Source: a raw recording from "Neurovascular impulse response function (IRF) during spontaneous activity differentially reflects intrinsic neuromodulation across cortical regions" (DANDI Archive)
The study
The authors image the dorsal cortex of awake, head-fixed mice through a wide-field microscope during spontaneous activity, and ask whether the coupling between neuronal activity and blood vessels depends on neuromodulation and arousal, and whether it differs across cortical regions.

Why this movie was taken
It is one of many resting recordings, not chosen for what it shows, so it may be uneventful. Female Thy1-jRGECO1a mouse, no stimulus. Four simultaneous panels show the same hemisphere (front up, midline at left), brighter meaning more; left to right: neuronal calcium (jRGECO1a), norepinephrine (GRAB-NE), total hemoglobin change (blood volume), deoxyhemoglobin change. Single cells are not resolved. Vessel outlines, or dimming as vessels dilate, can be artefacts in panels 1-2. The excerpt is 188 frames over 37.4 s, about 0.2 s apart, each averaging two frames of the processed change-from-baseline movie, lightly smoothed. No motion or bleaching correction was added. Contrast is set per movie; scale not recorded. Pupil diameter is 0.09-0.16 of eye diameter until about 36 s, then 0.19 (run median 0.21); whisking is 0.04-0.22 of the run maximum.

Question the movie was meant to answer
How do calcium, norepinephrine and hemoglobin signals vary over time and across the cortex during spontaneous activity, and how do they relate to each other and to arousal?

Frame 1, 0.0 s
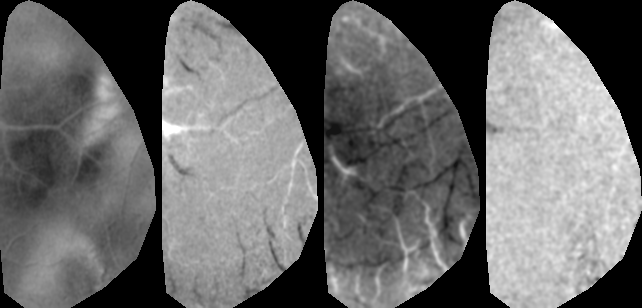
In this awake mouse, excitatory neurons, noradrenergic input and blood vessels interact across one dorsal cortical hemisphere. jRGECO1a reports pooled calcium, and so spiking and neuropil activity, mainly in Thy1-expressing pyramidal neurons. GRAB-NE reports norepinephrine, which locus coeruleus axons release widely. Active neurons normally dilate arterioles within a second or two, raising total hemoglobin and often washing out deoxyhemoglobin; norepinephrine can constrict vessels, so arousal may change this coupling. The recording asks how these signals covary without a stimulus.

The mouse starts in a low-arousal state by pupil size, well below the run median, although whisking (0.10) is close to its run median (0.11); drowsiness is possible but not established. Pyramidal activity is regional: calcium is high in an anterolateral strip, probably somatosensory cortex, and in a posterior patch, probably visual, but low in medial central cortex. Norepinephrine looks nearly uniform across the tissue; its dark posterior lines and bright lateral branches match high- and low-hemoglobin vessels, so they probably reflect absorption rather than local release. Blood volume is uneven, with posterior vessels filled, probably dilated arteries, while medial central tissue and several lateral branches hold less. Deoxyhemoglobin is high and comparatively even. Because blood lags neurons, one frame cannot show which activity produced this vascular pattern.

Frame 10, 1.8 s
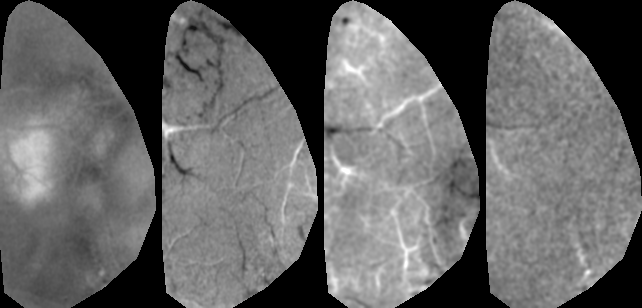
Pyramidal activity is moving between regions within fractions of a second, while the vessels change more slowly and more broadly. The anterolateral strip falls below its surroundings by 0.4 s, lateral and posterior patches then brighten in turn, and calcium is subdued at 1.0-1.2 s. At 1.4 s a strong burst fills medial central cortex, probably hindlimb and trunk sensorimotor areas; it peaks at 1.4-1.6 s and is already fading at 1.8 s. Such patchy, short-lived activation suits synchronized spontaneous network events in a quiet animal.

Blood volume creeps up, then rises steeply after 1.4 s across most of the hemisphere, except a posterolateral territory. Deoxyhemoglobin starts falling earlier, at 1.0-1.4 s, nearly everywhere. This fits arteriolar dilation bringing in oxygenated blood. The medial burst is too recent and too local to explain this broad change; earlier activity or a shared vascular drive is likelier. Tissue GRAB-NE drifts down, which could mean less norepinephrine or more absorption by added blood. A jump lasting one frame at 1.4 s is too brief to read as release and may come from a small movement.

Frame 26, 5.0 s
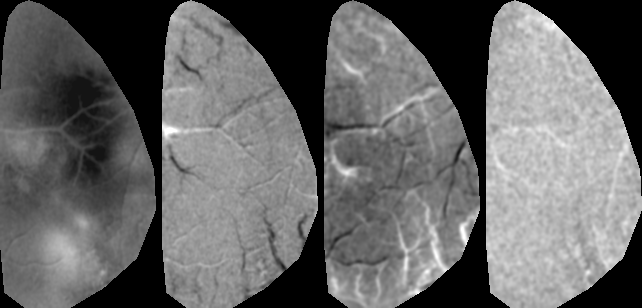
The vessels turn from filling to emptying and back within about 3 s, while pyramidal activity keeps moving between regions. The medial calcium burst lingers weakly to about 2.6 s, and anterolateral cortex is active around 3.0 and 3.4-3.6 s. At 4.6 s lateral and anterolateral somatosensory neurons fire the strongest burst of this stretch, spreading toward medial cortex. By 5.0 s the same territory is deeply quiet while a posterior, probably visual, patch is active. A burst followed within 0.4 s by silence suits alternating local up and down states, though the recording cannot confirm that.

Total hemoglobin falls steeply from 2.8 to 3.6 s across the hemisphere. Medial cortex nevertheless fills most and longest: its excess over the hemisphere peaks near 2.4 s, about 0.8 s after its burst, as local neurovascular coupling predicts on top of a shared swing. Volume then recovers, earliest anterolaterally, where neurons had fired. Deoxyhemoglobin bottoms near 2.8 s, then climbs and stays high, as expected if slower inflow leaves more deoxygenated blood.

GRAB-NE peaks at 3.6 s, in the same frame as the volume minimum, then falls. Release could promote constriction, but that coincidence fits residual hemoglobin absorption better.

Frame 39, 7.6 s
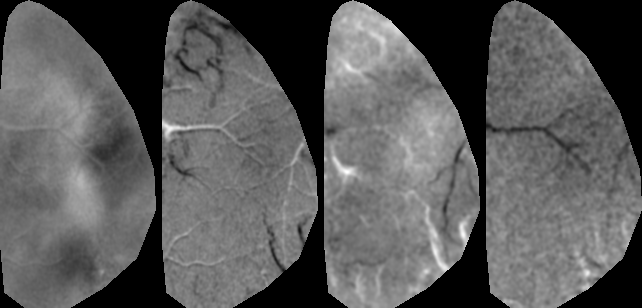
Local activity now visibly shapes the blood supply on top of the shared vascular swing. A posterior, probably visual, population and a narrow central strip are active at 5.2 s, and a broader lateral patch at 5.8 s. At 6.6 s lateral somatosensory neurons, probably including barrel cortex, fire the dominant burst of this stretch, already collapsing by 6.8 s and followed by silence at 7.2-7.4 s. Just anterior, neurons stay suppressed from 5.0 to about 7.0 s.

Blood volume echoes this map after a delay: the lateral territory fills from 7.0 s and peaks at 7.4 s, about 0.8 s after the burst, while a band over the suppressed anterior zone is empty at 6.6-7.2 s. That lag suits neurovascular coupling, although frontal cortex also fills without comparably strong calcium.

Deoxyhemoglobin eases after 5.6 s, then drops sharply after 7.0 s, first laterally over the filling territory. By 7.6 s a branching vessel, probably a vein, is strikingly depleted, suggesting oxygenated blood is reaching the drainage. GRAB-NE drifts lower; less norepinephrine could favour dilation, but the darkened frontal vessels again implicate absorption.

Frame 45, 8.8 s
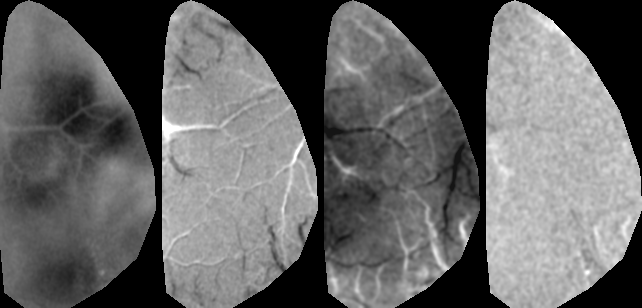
Pyramidal neurons across the sensorimotor cortex fire together and then fall silent, while the vessels swing back from filling to emptying. Small anterolateral and posterior patches are active at 7.8 s; at 8.0 s calcium surges from medial to lateral somatosensory cortex. By 8.2 s only a lateral focus remains strong, and silence begins anterolaterally at 8.4 s, deepens there, and reaches central cortex by 8.8 s. The pattern suits a synchronized up state followed by a down state. Overlying vessels look darker in the burst and lighter in the silence, probably because their calcium signal changes less than the tissue's.

Blood volume drops mainly from 8.0 to 8.4 s, even beneath the burst, so this fall looks like the shared vascular swing; the burst's own dilation may still be pending. Deoxyhemoglobin climbs throughout, and the depleted branching vein blends into its surroundings, trunk last, consistent with less oxygenated inflow. GRAB-NE rises to 8.4 s, when volume is lowest, and then eases. Constriction by norepinephrine is possible, but the shared turning point fits reduced absorption.

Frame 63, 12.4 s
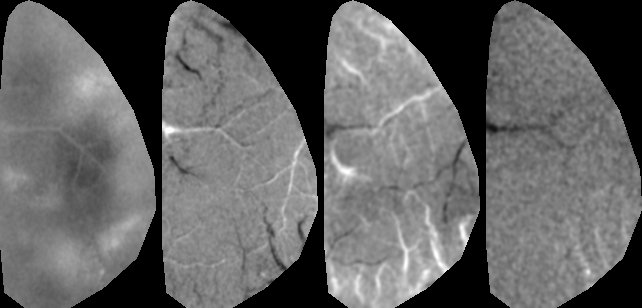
Pyramidal populations keep alternating between synchronized firing and silence, and the dominant burst shifts from lateral to medial cortex. Lateral somatosensory neurons, probably in barrel cortex, fire intensely at 9.4 s, and from 10.0 s their territory and much of central cortex are deeply suppressed for almost a second. Medial sensorimotor cortex then fires in an arc at 11.2 s and is quieter by 11.4-11.8 s. A burst followed by silence in the same territory supports local up and down states.

Lateral cortex swings from the most depleted territory to above the hemisphere average by 10.0-10.4 s, 0.6-1 s after its burst, as local neurovascular coupling predicts, while medial cortex stays low. Volume falls briefly at 11.2 s, then refills broadly by 11.8-12.4 s; the medial burst may contribute, but frontal filling implies shared drive. Successive troughs have come 2.8-4.8 s apart, faster than classical 0.1 Hz vasomotion and irregular.

Deoxyhemoglobin stays high through the first filling, then drops sharply after 11.6 s, and the branching vein is depleted again. GRAB-NE is lowest at 12.0-12.2 s, when vessels are full, which could reflect less norepinephrine or more absorption.

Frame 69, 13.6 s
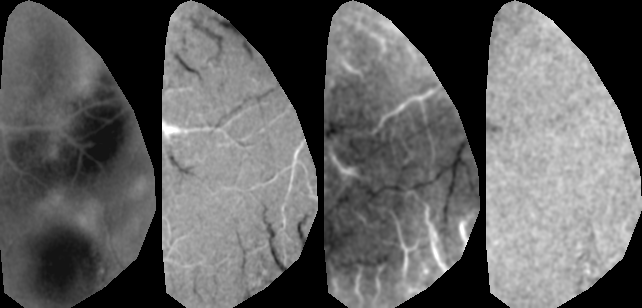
Pyramidal neurons in neighbouring territories split into opposite states while the vessels enter another emptying phase. A compact anterolateral focus, probably anterior somatosensory cortex, fires from 12.8 s, peaks near 13.2 s and fades by 13.6 s. Just behind it, neurons fall silent from 12.8 s and silence deepens; a separate rounded posterior patch, probably visual, shuts down from 13.2 s. Such sharply bounded silences suit local down states. They are not blood absorption, since blood volume is falling, which should brighten the signal.

Volume drops modestly from 12.6 s, mostly in central and medial cortex, too early for the new silences to have caused it, supporting a shared swing. Deoxyhemoglobin climbs mainly after 13.0 s. The vein's branches lose their depletion before its trunk, which persists only near the midline at 13.6 s, probably as deoxygenated blood drains medially. GRAB-NE brightens slightly and evenly, again ambiguous between norepinephrine and reduced absorption.

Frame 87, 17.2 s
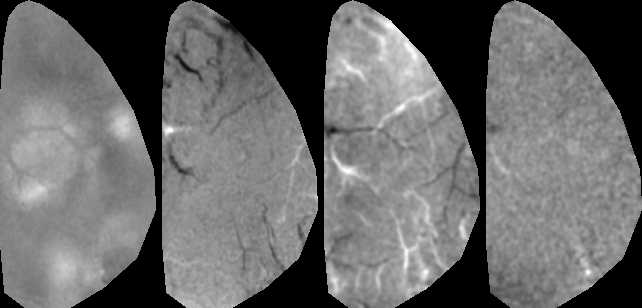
Pyramidal populations leave the previous silences and pass activity through a chain of brief regional bursts. The silences persist to about 14.2 s. Anterolateral neurons are active from 14.8 s and fire their strongest burst at 15.6-15.8 s, beside a silent lateral territory. After a lull, neurons at the lateral somatosensory edge fire at 16.6 s, then medial sensorimotor cortex joins from 16.8 s and is active with lateral and posterior foci by 17.2 s.

Blood volume is low at 14.0 and 16.0 s and higher at 15.0 and 17.2 s. Lateral cortex loses most around 16.2-16.6 s, shortly after its neurons fell silent, so a local deficit adds to the shared swing. Frontal vessels fill most without matching calcium, and the new lateral burst is too recent for much local response. Deoxyhemoglobin reaches its low near 15.2 s, just after the volume peak, climbs by 16.2-16.6 s and drops at 17.2 s; this lag fits washout by inflowing oxygenated blood. GRAB-NE again roughly mirrors volume, so it does not separate norepinephrine release from absorption.

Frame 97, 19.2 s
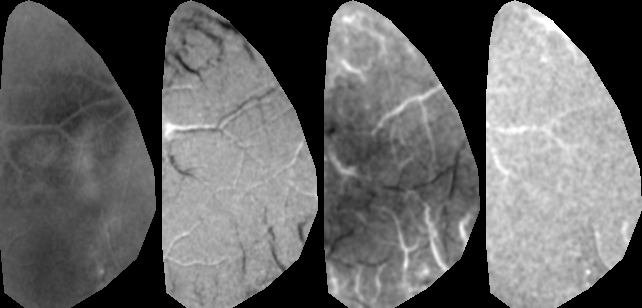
Pyramidal neurons gather into a strong multiregional burst and then fall silent, while the vessels empty along a shared swing. The medial activity peaks at 17.4 s, while whisking averages 0.22, its highest so far, so a small movement may accompany it, and disperses by 17.8 s. Lateral somatosensory and posterior, probably visual, populations fire together at 18.4 s beside a silent medial zone, and the burst spreads centrally and anteriorly at 18.6 s. By 18.8 s the activity has contracted, with silence at its anterolateral edge, and by 19.2 s most of the hemisphere is quiet. This suits a widespread down state; blood volume is still low, so absorption cannot explain the dimming.

Volume peaks near 17.6 s and bottoms near 18.6 s, about 2.6 s after the previous trough. Medial cortex keeps a small excess to about 18.0 s, as its own burst would predict, then empties with the rest.

Deoxyhemoglobin is lowest at 18.0 s, and the branching vein is most depleted at 18.0-18.4 s. Its branches recover before its trunk, and by 19.2 s it carries excess deoxyhemoglobin, consistent with medial drainage after inflow slows. GRAB-NE again mirrors volume, leaving release unresolved.

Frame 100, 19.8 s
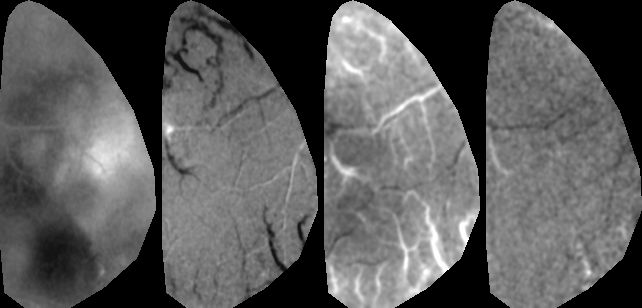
Pyramidal neurons in lateral cortex end the widespread silence together, while a posterior population goes more deeply silent and blood refills the hemisphere. Lateral calcium begins rising at 19.4 s, resolves into anterolateral, lateral and posterolateral foci at 19.6 s, and becomes one broad somatosensory burst, probably including barrel cortex, by 19.8 s. Several local groups probably enter an up state almost together. The posterior, probably visual, patch darkens sharply from 19.6 s; blood volume shows no matching local excess, so this is probably a real down state.

Volume is already rising at 19.4 s, including frontally, too early and too broad to be the burst's own dilation. It is the next shared refill, with medial and posterior tissue lagging. Deoxyhemoglobin then falls, mostly after 19.4 s. The branching vein clears from its anterior branch first and its trunk is depleted by 19.8 s, whereas a curved midline vessel retains excess, perhaps because it drains the poorly refilled medial territory. GRAB-NE dims as volume rises, again ambiguous.

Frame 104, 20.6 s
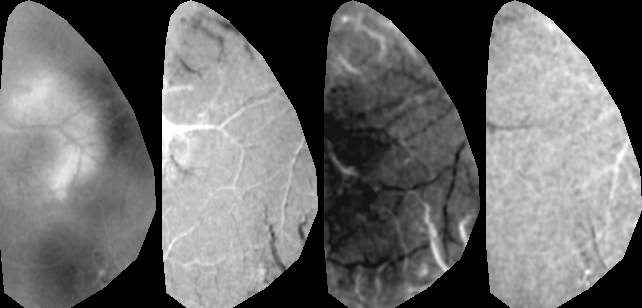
Pyramidal neurons push the lateral burst to a brief peak, then pass activity medially, while the vessels begin a strong emptying phase. Lateral somatosensory calcium peaks at 20.0 s, drops at 20.2 s as the posterior silence weakens, and fires again with central cortex at 20.4 s. By 20.6 s activity forms an arc through anteromedial and central cortex around a quieter medial core, leaving the anterolateral edge silent. This suggests up states recruited in sequence, although spread is not proven.

Blood volume falls mainly after 20.0 s as a shared swing, about 2 s after the last trough. The loss is deepest over medial cortex, whose core neurons had been silent at 19.8-20.2 s, so a delayed local deficit probably adds to it. Deoxyhemoglobin rises after 20.2 s despite the smaller volume, so oxygenated blood must be falling steeply. The branching vein again keeps its depletion longest near the midline.

GRAB-NE brightens markedly everywhere. Release may contribute to constriction, but vessels losing hemoglobin light up most, so absorption clearly contributes.

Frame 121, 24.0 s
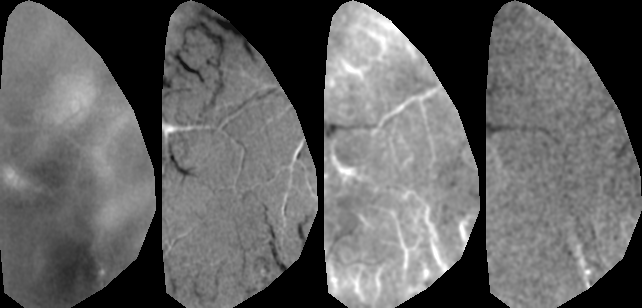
Blood refills the hemisphere along the map of recent neuronal firing, while pyramidal populations keep alternating between bursts and silence. Lateral cortex regains volume first, at 20.8-21.2 s, about a second after its 20.0 s burst, while medial cortex stays empty. The posterior, probably visual, territory is most depleted near 21.2 s, over a second after its neurons fell silent at 19.8 s. Both delays fit local neurovascular coupling.

The medial burst is mostly over by 20.8 s. Lateral neurons then fire strongly twice, at 21.6 and 22.0 s, with a lull between and an anterior-central zone silent at first. They fall silent by 22.4 s as a posterolateral band activates. Silence is deepest anterolaterally at 23.0 s and occupies a more posterior lateral patch at 23.4 s; by 24.0 s anterolateral neurons are active again. The posterior patch goes silent near 21.8, 22.6 and 24.0 s with recoveries between, which suits local up-down alternation.

Volume dips at 22.4 s, about 1.8 s after the previous trough, then fills frontal, posterior and finally medial vessels by 24.0 s. Deoxyhemoglobin peaks near 21.0 s and again around 22.8 s, while volume is already recovering, and is low by 24.0 s, fitting delayed washout. GRAB-NE ends dim, with frontal vessels darkest, so absorption still confounds any fall in norepinephrine.

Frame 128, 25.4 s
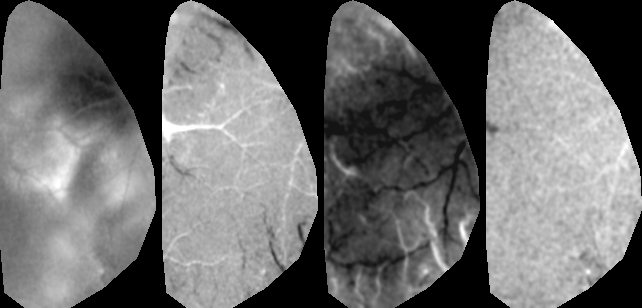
The hemisphere loses blood in a steep shared swing, while pyramidal neurons shift from scattered foci to a broad sensorimotor burst. Lateral vessels begin emptying by 24.2 s, and most frontal-central and medial tissue follows from 24.8 s, whereas the curved medial vessel and several posterior vessels, probably arteries, stay relatively full. The fall precedes the burst, so it cannot be a response to it. It is deepest in anterolateral cortex, where neurons stay suppressed from 24.6 s, so missing local drive probably adds to the shared fall.

Posterolateral neurons are active at 24.2 s and lateral and central foci at 24.8 s. Medial cortex is deeply silent at 25.0 s, then fires with lateral somatosensory cortex by 25.2 s; anterolateral neurons remain silent. This suits an abrupt down-to-up transition.

The branching vein stays most deoxyhemoglobin-depleted at 24.4-24.8 s, just after the tissue low at 24.2-24.4 s, then loses this, last at the midline. Deoxyhemoglobin rises widely as volume falls, implying a steep loss of oxygenated blood. GRAB-NE brightens after 24.4 s, especially in emptying vessels; the pupil stays small, so absorption explains at least part of it.

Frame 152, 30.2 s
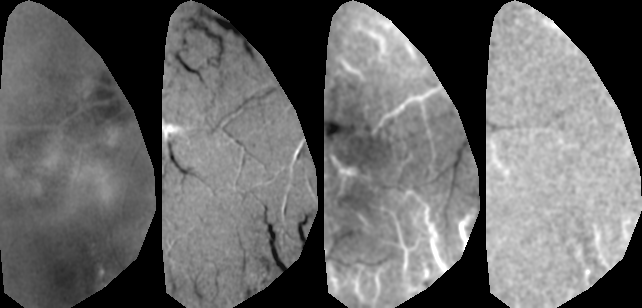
Pyramidal neurons drop from the medial burst into deep silence, then pass activity between neighbouring territories and fall silent again as blood refills the hemisphere. By 26.2 s silence fills medial sensorimotor and anterior-central cortex. Blood volume has already recovered, so absorption could add slightly, but the sharply bounded silence suits a local down state. Anterolateral neurons at the hemisphere's edge fire at 26.4 s and fall silent again at 27.2-27.4 s; a lateral focus fires at 27.6 s and central neurons at 27.8 s. Anterolateral neurons are active from 28.2 to 29.0 s and again at 29.4 s. At 29.6-29.8 s a broad medial-to-central population enters one of the deepest silences so far, and by 30.2 s activity is modest.

Volume refills steeply by 26.0-26.6 s, central and lateral cortex soon after the 25.2 s burst, then peaks frontally near 27.4 s, dips mildly at 28.6-29.4 s and partly refills. The frontal filling again implies shared drive. Deoxyhemoglobin peaks near 26.0 s, when the branching vein carries excess, reaches a shallow low at 28.4 s and rises again by 29.6 s. The vein is depleted by 27.8 s, fitting delayed washout. GRAB-NE dims as vessels refill, without clear evidence of norepinephrine release.

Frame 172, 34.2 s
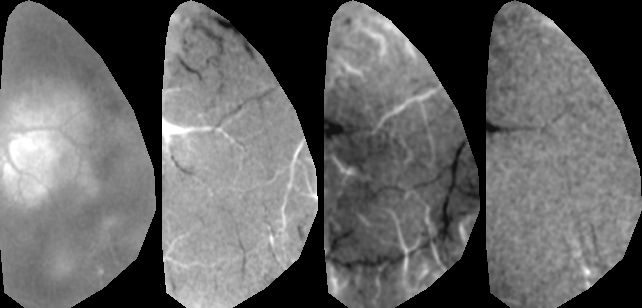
Pyramidal populations go from scattered foci into the deepest hemisphere-wide silence so far and then a strong medial burst, while the vessels resume a deep shared swing. An anterior-central focus at 30.8 s gives way to intense anterolateral firing beside a silent central zone at 31.6 s, then to separate anterior-central and lateral foci at 32.2 s. By 32.8 s central cortex and the posterior, probably visual, patch are silent; silence deepens and spreads at 33.0 s and is only partly lifted at 33.6 s. Medial sensorimotor neurons start firing at 34.0 s and are strongly active by 34.2 s, suggesting a down-to-up transition across a shared territory. Whisking over 33.0-34.5 s is above its run median, so a small movement is possible.

Volume peaks near 30.8 and 33.4 s around a 32.0 s trough. It refills even over silenced neurons, and falls as the medial burst begins, whose own dilation may be pending. Deoxyhemoglobin is low at 31.2 s, peaks near 32.6-32.8 s and is falling again by 34.2 s, with the vein's midline trunk depleted at both lows, consistent with delayed washout. GRAB-NE still mirrors volume, and the small pupil gives no support for arousal.

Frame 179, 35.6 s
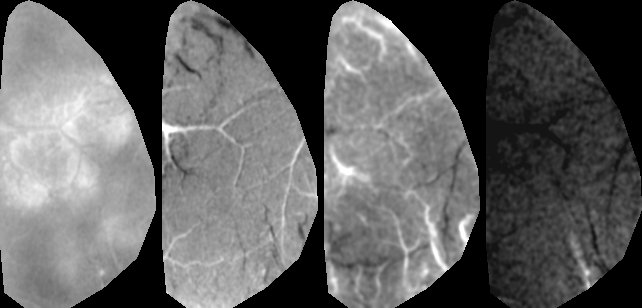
Pyramidal neurons finish the medial burst, fall quiet and reactivate across a wider territory, while fresh oxygenated blood floods the hemisphere. Medial sensorimotor firing peaks near 34.4 s and is gone by 35.2 s. The posterior, probably visual, population fires at 34.6 s, then turns quiet by 35.2 s. By 35.6 s anterolateral and medial neurons fire broadly, strongest around the earlier medial core, which may still be recovering. Bright lines there follow the branching vein and are probably reduced absorption.

Blood volume climbs from 34.4 s to its highest in the excerpt so far at 34.8-35.2 s, frontally as well as medially, 1.4-1.8 s after the previous peak, so the shared swing is irregular. Medial cortex rises from below the hemisphere average to well above it by 35.0 s, about 0.6 s after its burst peaks, and keeps that excess at 35.6 s as volume eases elsewhere. The burst therefore probably added its own dilation to the shared filling. Deoxyhemoglobin keeps dropping to its deepest low so far, strongest around the vein and medial-central tissue. GRAB-NE falls to its own low at 35.0 s, exactly when vessels are full, then recovers as volume falls, so release remains unresolved. Whisking is above its run median, so movement may have helped drive these changes.

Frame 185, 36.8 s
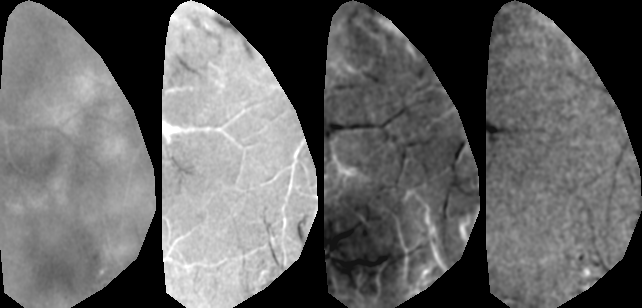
Pyramidal neurons push the sensorimotor burst to the strongest hemisphere-wide activity of the recording so far and then return toward their usual level, just as the mouse shows its first sign of rising arousal. Firing grows through medial and anterolateral cortex until 36.0 s, strongest in a ring around a less active medial core, and subsides by 36.6 s. The core quietens first, perhaps still refractory from the 34.4 s burst, but neither it nor the posterior patch is silent at 36.8 s; both sit slightly above their averages. Calcium also rises weakly in every other region while deoxyhemoglobin is near its lowest, so part of that diffuse rise could be reduced absorption.

GRAB-NE keeps climbing, from below its baseline to among its highest values, and the pupil widens to 0.19 after about 36 s, still below the run median. Outside frontal cortex, tissue becomes brighter than its earlier relation to hemoglobin predicts, although blood loss is deepest posteromedially, so norepinephrine release is now supported alongside reduced absorption.

Blood volume falls despite the burst, perhaps through the shared swing, aided by norepinephrine-driven constriction. Medial cortex nevertheless holds clearly more blood than the rest of the hemisphere, consistent with dilation by its own neurons. Deoxyhemoglobin rebounds as washout ends, with depletion persisting last in the vein's midline trunk.

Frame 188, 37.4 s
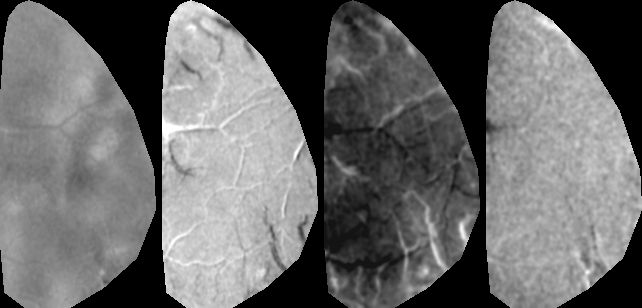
Pyramidal neurons fire one more brief burst at the anterolateral edge, while the vessels keep emptying. Calcium jumps at 37.0 s in anterolateral and lateral, probably somatosensory, cortex and has collapsed by 37.2 s. By 37.4 s a small lateral focus is active beside a quieter zone on its medial side, and most other regions are near or above their average level rather than silent. Such a short event suggests a local up state that failed to spread.

Blood volume falls further, most in posteromedial cortex, and deoxyhemoglobin climbs nearly everywhere, so oxygenated blood is being lost steeply. Medial sensorimotor cortex still holds more blood than the rest of the hemisphere at 37.0 s, but this excess has almost gone by 37.4 s. The large burst near 36.0 s therefore probably spared its own territory for about a second, while shared constriction set the overall fall. Only the vein's trunk at its midline end still looks depleted, as delayed drainage predicts.

GRAB-NE stays high, without a clear further rise as volume drops, and remains brighter than hemoglobin alone would predict. With the wider pupil, sustained norepinephrine is likely and could support this constriction, but the excerpt ends before cause or outcome can be tested.

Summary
Pyramidal neurons, noradrenergic input and vessels interact here on different spatial scales. Thy1 populations alternate between local synchronized firing and silence lasting a fraction of a second to about a second, probably up and down states in a quiet, possibly drowsy mouse. Lateral and medial sensorimotor groups often fire in turn (9.4 and 11.2 s; 16.6 and 17.2 s; 20.0 and 20.6 s), with broader silences at 10.0-10.8, 14.0 and 33.0 s.

Blood volume carries two components. A shared swing accounts for about two thirds of its variance, with troughs 1.8-4.8 s apart, filling at 17.6, 24.0 and 34.8-35.2 s and emptying steeply by 3.6, 20.6 and 25.4 s. On top of it, each territory fills about 0.8-1 s after its own neurons fire. Deoxyhemoglobin usually falls within about a second of filling and rises with emptying, as expected when oxygenated inflow grows and shrinks. GRAB-NE mostly mirrors blood volume without delay. Near 36 s a large sensorimotor burst, brighter GRAB-NE and a wider pupil coincide as volume falls.

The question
The movie answers much of it. Calcium is regional and fast, blood volume is partly local and partly shared, and deoxyhemoglobin and GRAB-NE are nearly hemisphere-wide. Once the hemisphere average is removed, calcium predicts local blood volume 0.8-1 s later across most of the cortex (median correlation about 0.4, against at most 0.05 for mismatched times). Examples are lateral filling at 7.4, 10.0-10.4 and 20.8-21.2 s after lateral bursts, and medial filling at 2.4 and 35.0 s. Three other recordings of the dataset, one from this mouse, show the same lag. The hemisphere average itself is not explained by average calcium. Other work in awake mice also found separate local and global components, the global one following pupil diameter [PMC4922613].

GRAB-NE and blood volume are anticorrelated (about -0.8) with no useful delay, as absorption predicts; blood can explain a large part of GRAB signals [PMC12119086]. Only after 36 s is GRAB-NE clearly brighter than hemoglobin predicts, outside frontal cortex, together with the wider pupil. Release then is likely, but a single onset at the end leaves dependence of coupling on arousal essentially untested.

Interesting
1. The shared swing is mostly faster than classical 0.1 Hz vasomotion and often starts before local firing. Whisking is higher when volume fills and medial sensorimotor neurons are active, and volume then falls over the next 1.5 s. Small movements, known to drive spontaneous hemodynamics [PMC8802326], are therefore a candidate, alongside autonomic or pressure changes; aliased heartbeat is unlikely but not excluded. Confidence is high for the shared swing, low for its cause. Test with body-movement video, blood pressure, respiration and faster imaging.

2. Neighbouring territories take opposite states, and the posterior, probably visual, patch repeatedly falls silent (13.6, 19.8, 33.0 s). Medial cortex fires as a ring around a core active 1.6 s earlier (36.0 s), perhaps from local refractoriness. Silences also leave a mark in the blood: posterior volume is lowest near 21.2 s, 1.4 s after its silence. This could be local sleep-like activity; confidence is moderate for down states, low for refractoriness. Test with EEG, laminar recordings and paired optogenetic stimulation.

3. The branching vein often keeps its deoxyhemoglobin depletion longest in its midline trunk (8.4, 25.2, 31.8 s), suggesting medial drainage delays washout. The delay relative to its branches is at most about 0.2 s on average, and a wide trunk would also stay visible longer, so confidence is moderate for the order and low for flow. Test by tracking red cells or an injected dye.

